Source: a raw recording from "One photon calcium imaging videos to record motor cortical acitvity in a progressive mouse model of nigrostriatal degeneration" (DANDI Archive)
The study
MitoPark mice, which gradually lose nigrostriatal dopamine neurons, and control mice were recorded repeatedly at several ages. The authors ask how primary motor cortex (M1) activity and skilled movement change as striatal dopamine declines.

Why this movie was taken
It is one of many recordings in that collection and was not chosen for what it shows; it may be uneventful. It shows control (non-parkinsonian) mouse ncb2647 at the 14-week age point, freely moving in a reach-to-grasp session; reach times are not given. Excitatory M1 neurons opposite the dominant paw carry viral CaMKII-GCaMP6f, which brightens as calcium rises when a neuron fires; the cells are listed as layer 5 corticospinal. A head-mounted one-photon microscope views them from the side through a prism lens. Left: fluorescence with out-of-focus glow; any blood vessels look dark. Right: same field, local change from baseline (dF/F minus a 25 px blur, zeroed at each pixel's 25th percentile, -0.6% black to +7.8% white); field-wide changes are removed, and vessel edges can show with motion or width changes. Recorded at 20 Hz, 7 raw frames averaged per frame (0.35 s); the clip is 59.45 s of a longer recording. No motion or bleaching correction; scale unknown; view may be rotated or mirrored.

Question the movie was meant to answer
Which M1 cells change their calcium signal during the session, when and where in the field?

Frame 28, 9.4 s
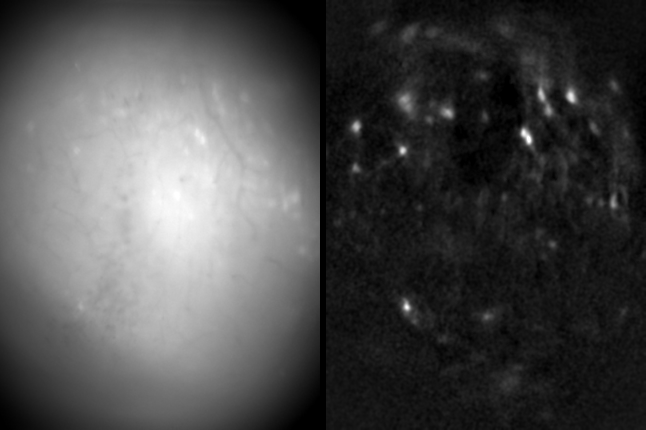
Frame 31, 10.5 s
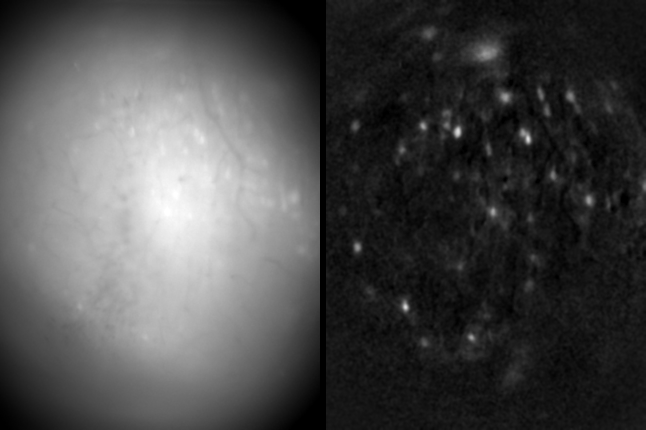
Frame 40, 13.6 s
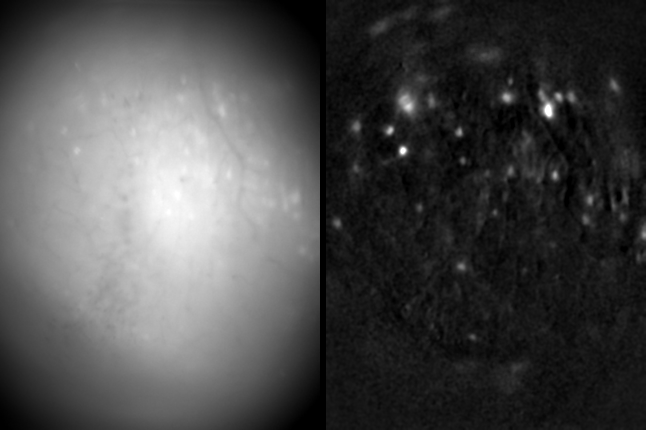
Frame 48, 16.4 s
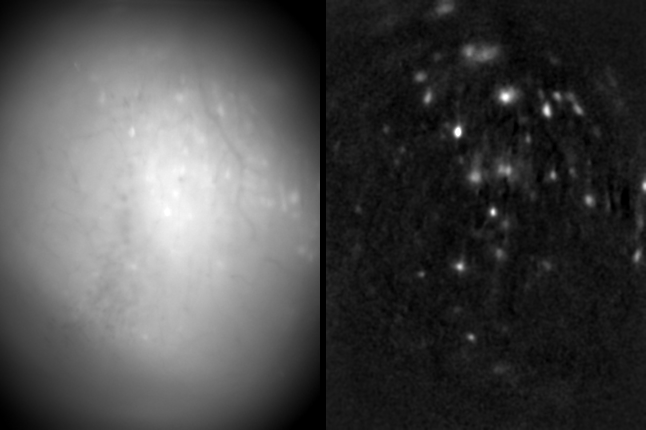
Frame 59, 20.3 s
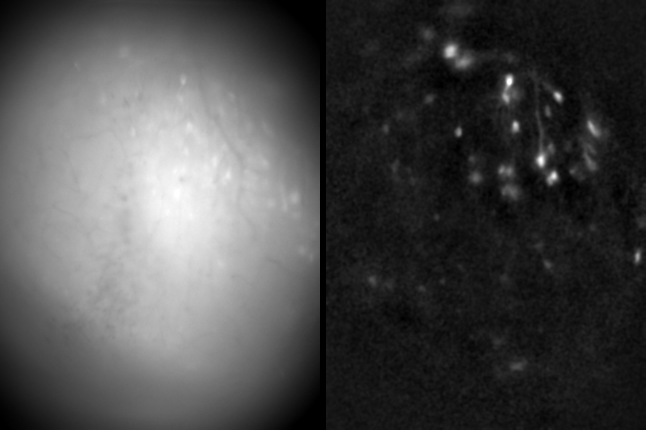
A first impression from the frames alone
A two-step motif: the upper-vessel group fires, then the near-side central cluster follows within about a second. The cluster is lit shortly after or late in upper-vessel events: 9.4 then 10.1 s, 14.0 then 15.0 s, 33.9 then 34.3-35.0 s, 39.5 then 40.6 s, 45.5 then 45.8 s, and 50.4 then 50.7-51.4 s. One cluster member, with a long thin downward process, lies at the same position at 15.0, 34.3 (from the notes) and 50.7 s. The notes linked the last two but not the 15.0 s case, and treated the follow-up as a separate dispersal. Inference: the two groups may be successive phases of one short movement, or share input with a delay. The clip stops at the start of another upper-vessel event (59.5 s), so the idea predicts that the cluster fires just after the clip ends.

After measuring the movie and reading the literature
Two motor cortex cells repeatedly follow another group
In one minute of recording from one control mouse, a small group of motor cortex cells lit up together six times, and each time the same two other cells lit up after it, one within about 0.2 to 1.1 seconds and the other about half a second later; what the mouse was doing is not known.

First, what failed. A field-wide order of firing across 24 cells did not hold when cells were chosen on some events and tested on others: rho 0.87 one way, -0.07 the other, no split below p=0.07. That broader claim is dropped. The tests that would decide cause, namely alignment to filmed behaviour, the full 20 Hz session and the two seconds after the clip, cannot be run here.

What is seen is narrower and solid. Cells beside the upper vessel, (214,93) and (245,97), became active together at 9.3, 13.7, 33.7, 39.3, 45.2 and 50.1 s. In 6 of 6 events the cell with the long downward process, (117,136), rose next, and it had no other onset in the clip (6 of 6 accounted for). In 6 of 6, (97,126) came about 0.5 s later still. Sliding the six-event train across the movie, with all cells' co-activity intact, never gave a six-for-six follower in 563 positions. Frames show it by eye. A lone leading onset at 0.64 s, without (245,97), was not followed by (117,136).

The reader's group of cells is only partly right. (121,125) follows in 4 of 6 and (132,132) in 5 of 6 but fires often; (137,144) is unreliable. Late cells are not closer together than chance (p=0.61), so 'one place then another' is not supported, though few cells were available.

Could processing have made it? Image motion is about 1 px, raw and filtered traces agree in 8 of 8 cells, and 3 of 3 empty spots stay quiet. Averaging to 0.35 s makes the shortest lags uncertain, but not the longer ones. A 59 s excerpt may catch one passing bout of behaviour.

Cause is inference. Successive phases of one movement is my preferred reading (0.55); two successive actions is close behind (0.28). The image shifted at all six events, yet 3 of 10 such shifts had no leading onset. In the one prolonged event all 12 cells examined responded at their latest, which speaks against a fixed delay, but it is one event and the other five show no advantage for end-locking. Lag-duration correlations share a measured onset and are inflated.

None of 5 other mice showed an equal motif. The source paper already reports M1 clusters peaking at different times around grasp, and PMC9620742 shows layer 5B onsets tiling a movement. What is left is a clean single-event example in one mouse.

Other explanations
1. Two separate actions, each driving its own cells (e.g. reach, then retrieve or eat), or two fused reaches in the long event: about 0.28; cannot be separated without video. For: (121,125) and (97,126) also follow the partial 0.64 s event without (117,136). Against: (117,136) never fires alone (0 of 6).
2. Shared or direct synaptic drive with fixed delay: about 0.08. For: steady 0.5 s spacing between (117,136) and (97,126), 6 of 6. Against: lag of (117,136) runs from 0.17 to 1.06 s.
3. Slower indicator rise in followers: about 0.04. Against: lag changes between events in the same cell.
4. Motion, focus or 25 px background-subtraction artefact: about 0.03. Against: raw-panel agreement and quiet control spots.
5. Coincidence or event selection: about 0.02 for the two named followers. For the wider whole-field order chance is NOT excluded.
Processing: 7-frame (0.35 s) averaging cannot create lags of two or more bins, but the 0.17-0.34 s lags are about one bin and come from interpolation; their order is seen, their exact values are not secure. The blur cannot create a localised late spot about 100 px from the leading cells. Taking 59.45 s of a session more than 20 times longer limits events to six and can make a passing bout look like a rule.

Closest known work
Nearest, opened: PMC9620742 (passages): mouse layer 5B PT and IT cells in a push/pull lever task; onsets start about 300 ms before movement, tile the window and are spatially distributed without spatiotemporal clustering. Same: staggered, repeatable timing in layer 5. Different: head-fixed, cued, trial averages. Left as new: only that two named cells follow another group in single, unaveraged events of a freely moving mouse.
PMC13252005 (opened, passages): same dataset; clusters with different peak times, as averages.
PMC13149988 (opened, passages): freely moving mice, GRIN lens, M1 pyramidal cells sequential around lever press.
PMC13331482 (opened, passages): reach-to-grasp, layer 2/3, consistent peak timing in M1, subpopulations intermingled.
PMC10175564 (opened, passages): corticospinal temporal coding with learned prehension, averaged.
PMC13738721 (abstract only): corticospinal cells with increased or decreased activity arranged by depth.
PMC10246015/PMC11358606 (abstract only): spatial and temporal movement parameters encoded independently.
PMC6555419 (not in the open collection): title only.

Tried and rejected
- Whole-field ordered sequence of 24 cells: withdrawn after cross-validation.
- Anatomical two-group story: not supported. Within 24 selected cells, late cells (10) are no closer together than chance (142 vs 137 px, p=0.61), early cells (14) likewise (131 vs 136 px, p=0.30), and distance does not predict lag difference (rho 0.11, p=0.12). With so few cells, this is weak evidence of no grouping.
- Movement in general as trigger: 3 of 10 image-shift episodes lack a leading onset.
- End-of-phase timing as a firm result: rests on one event.
- Equal motif in other movies: 0 of 5.
- Prediction after clip end: not testable.

